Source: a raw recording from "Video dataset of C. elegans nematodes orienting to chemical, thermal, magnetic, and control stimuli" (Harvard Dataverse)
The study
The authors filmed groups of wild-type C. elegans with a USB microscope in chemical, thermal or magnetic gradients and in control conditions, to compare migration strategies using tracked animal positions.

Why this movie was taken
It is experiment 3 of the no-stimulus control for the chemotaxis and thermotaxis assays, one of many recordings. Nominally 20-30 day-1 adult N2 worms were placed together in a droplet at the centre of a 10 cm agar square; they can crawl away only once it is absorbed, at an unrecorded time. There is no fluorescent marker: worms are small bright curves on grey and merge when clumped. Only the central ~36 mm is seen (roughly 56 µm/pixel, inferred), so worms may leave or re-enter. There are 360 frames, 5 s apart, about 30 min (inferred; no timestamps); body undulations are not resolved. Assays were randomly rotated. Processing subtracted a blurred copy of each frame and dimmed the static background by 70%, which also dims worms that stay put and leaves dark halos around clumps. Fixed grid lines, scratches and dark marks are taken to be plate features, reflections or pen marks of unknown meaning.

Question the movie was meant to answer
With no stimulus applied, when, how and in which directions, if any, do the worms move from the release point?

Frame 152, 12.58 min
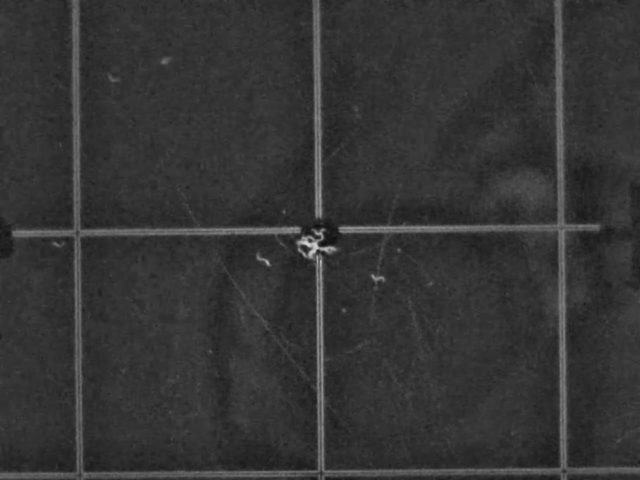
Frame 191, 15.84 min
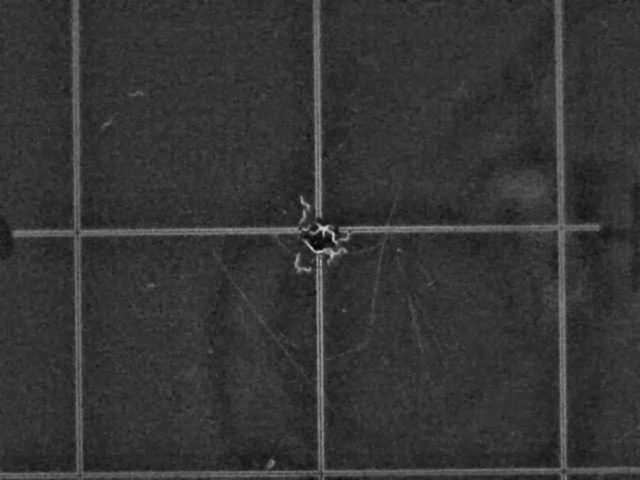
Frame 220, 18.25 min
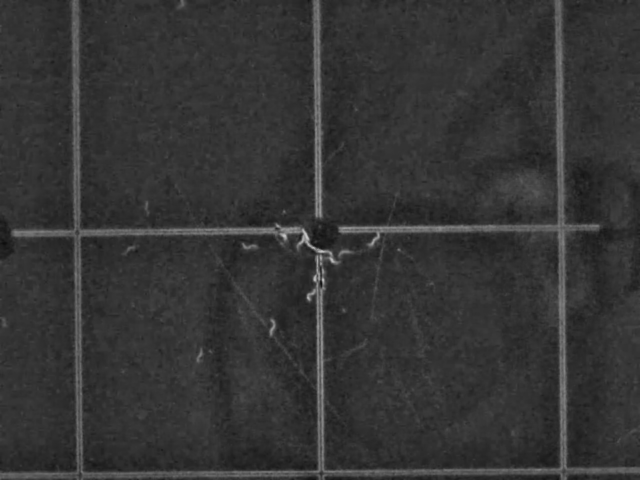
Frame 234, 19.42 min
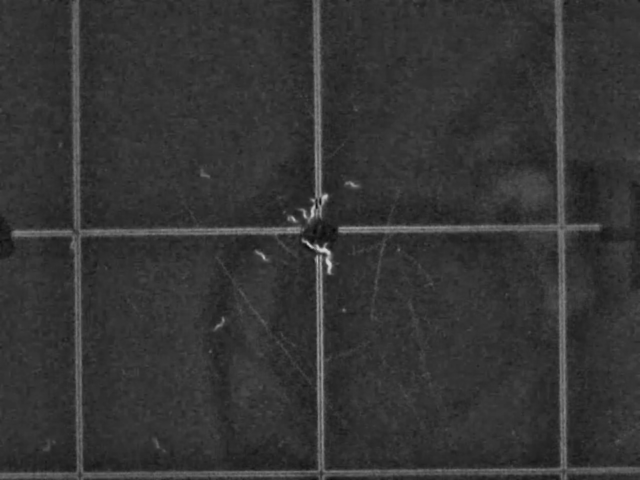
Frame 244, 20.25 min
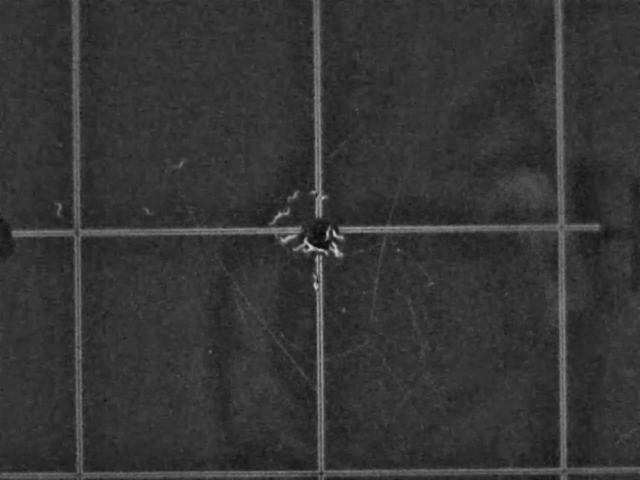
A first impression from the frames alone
Strong one-sided spread of free worms without an applied stimulus. From about 12.6 min almost every distant worm lies in one half of the plate, although worms near the centre move in all directions. Earlier counts in the notes give about 99% until 20.25 min and roughly 80-90% afterwards, which is more skewed overall than three sibling controls. Distant worms in the favoured half look fainter there, so a detection bias would probably hide the skew rather than create it. An uncontrolled cue (odour, temperature, humidity, light, tilt or agar moisture) is possible. Repeat visits by the same few animals could also produce it. The result matters because this recording serves as a null reference for taxis assays.

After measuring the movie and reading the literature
Unstimulated worms mostly roamed one half-plate
In one of four unstimulated control films, about 92% of sightings of worms far from the release point after 12 minutes were on the left, but only 5 to 14 separate trips out could be followed, so a real local difference and repeat trips by a few animals cannot be told apart.

The deciding test, one bearing per animal, could not be run because worms lose identity in the central clump; and no environmental cue was measured. What follows is one film.

The skew itself is real. From frame 152, 1029 of 1114 detections beyond ~4 mm lay left (92.4%): 98.7% to frame 246, 87.7% after. It grew with time, from 0.61 in the best half early to 0.93 late. Imaging did not make it: noise is equal in all quadrants, injected worms are recovered equally on both sides, and worms were plainly visible on the right earlier. The background subtraction and static dimming act equally on moving worms of both halves; the tracking, not the raw film, inflated my first trip counts.

Counted strictly, from inside 60 px and only after a return there, late trips went left in 12 of 14 cases at 90 px, 9 of 10 at 110 px and 5 of 5 at 160 px (p 0.0025, 0.016, 0.04, if independent). That is weaker than my first count suggested. No traced trip falls in frames 152-211, so the cleanest part of the skew belongs to worms whose exits were not followed. Having picked a striking film and start frame, only the 90 px result survives a fourfold correction. Four to six effective trips would make the occupancy unremarkable (p 0.14-0.04).

The worms looped out and back: late net heading is 0.02 (CI -0.08 to 0.12). This does not exclude taxis. The diacetyl film LINCTX_6 drifts early (0.30) but also not detectably late (0.07, CI -0.11 to 0.24) while remaining one-sided.

None of three control films matches it over the same window (0.63-0.75), and their late trips are undirected. They do show strong skews over shorter windows, in differing directions. LINCTRL_4 shares brighter worms on the right but leans right, which speaks weakly against lighting.

I cannot choose between a weak local inhomogeneity (about 45%) and repeat trips by few persistent animals plus selection (about 45%). Unknown gradients are a recognised confound in worm plate assays (PMC11953739) and single worms hold directions unprompted (PMC3818405). What remains is one more example of a familiar problem, in an archived control: a single unstimulated plate can be strongly lopsided, so position-based null comparisons should pool plates. The preprint was not available to check whether it shows this.

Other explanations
(1) Few animals making repeat trips in their own persistent direction, plus selection of the most skewed film: about 45%. For: only 5-14 traced trips; if these are 4-6 independent units the occupancy skew has p 0.14-0.04; controls are skewed in short windows; single worms keep directions without stimulus (PMC3818405). Against: several animals are out at once (up to 9 detections at frame 331; about 7 by eye), though these may not have left independently.
(2) Fixed light or reflection: about 4%. LINCTRL_4 also has brighter worms on the right but leans right; one film, so weak evidence against.
(3) Self-reinforcing use of tracks or secretions: about 3%, untested.
(4) Detection or processing artefact: about 3%; contradicted by checks.
Taxis toward an unnoticed cue is one form of the best explanation and is not excluded.

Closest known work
PMC11953739 (passages opened), nearest: uses opposed arenas and a dispersal score because unknown gradients in lab or arena can skew worms. Same confound; differs in assay, and shows no out-and-back one-sided exploration. Left as new: one example in an archived control film.
PMC3818405 (passages opened): individual unstimulated worms keep direction for tens of minutes, with no shared sector and no correlation between successive worms on one plate. Same: individual persistence. Differs: here several animals are on one side at once.
PMC5662291 (passages opened): isotropic plates give very small drift and a decline in turning over ~765 s. Same: near-zero drift; differs: one-sided occupancy.
PMC5898907 (passages opened): same lab, rotates apparatus and uses a fan against unintended gradients.
PMC4759535 (abstract only): hydrotaxis on agar, so moisture is a plausible cue.

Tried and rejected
Crossing counts without return to the centre were replaced by strict trips: 11/11 at 160 px became 5/5, and its p of about 1e-4 became 0.04. A turn-back count that included tracks starting far out was replaced. The first detection run gave no output and was completed in a check. The claim that drift separates this film from chemotaxis was dropped, because late LINCTX_6 also has near-zero drift, as was the claim that drift indices make a good null: this film's early drift along its own axis is 0.15 (CI 0.05-0.24) and LINCTRL_7's is -0.22 (CI -0.35 to -0.06). Per-animal identity was not attempted because worms merge. A correlated-random-walk simulation was not run; the excursion Monte Carlo has assumed durations and spread. LINCTRL_7 includes slow objects.

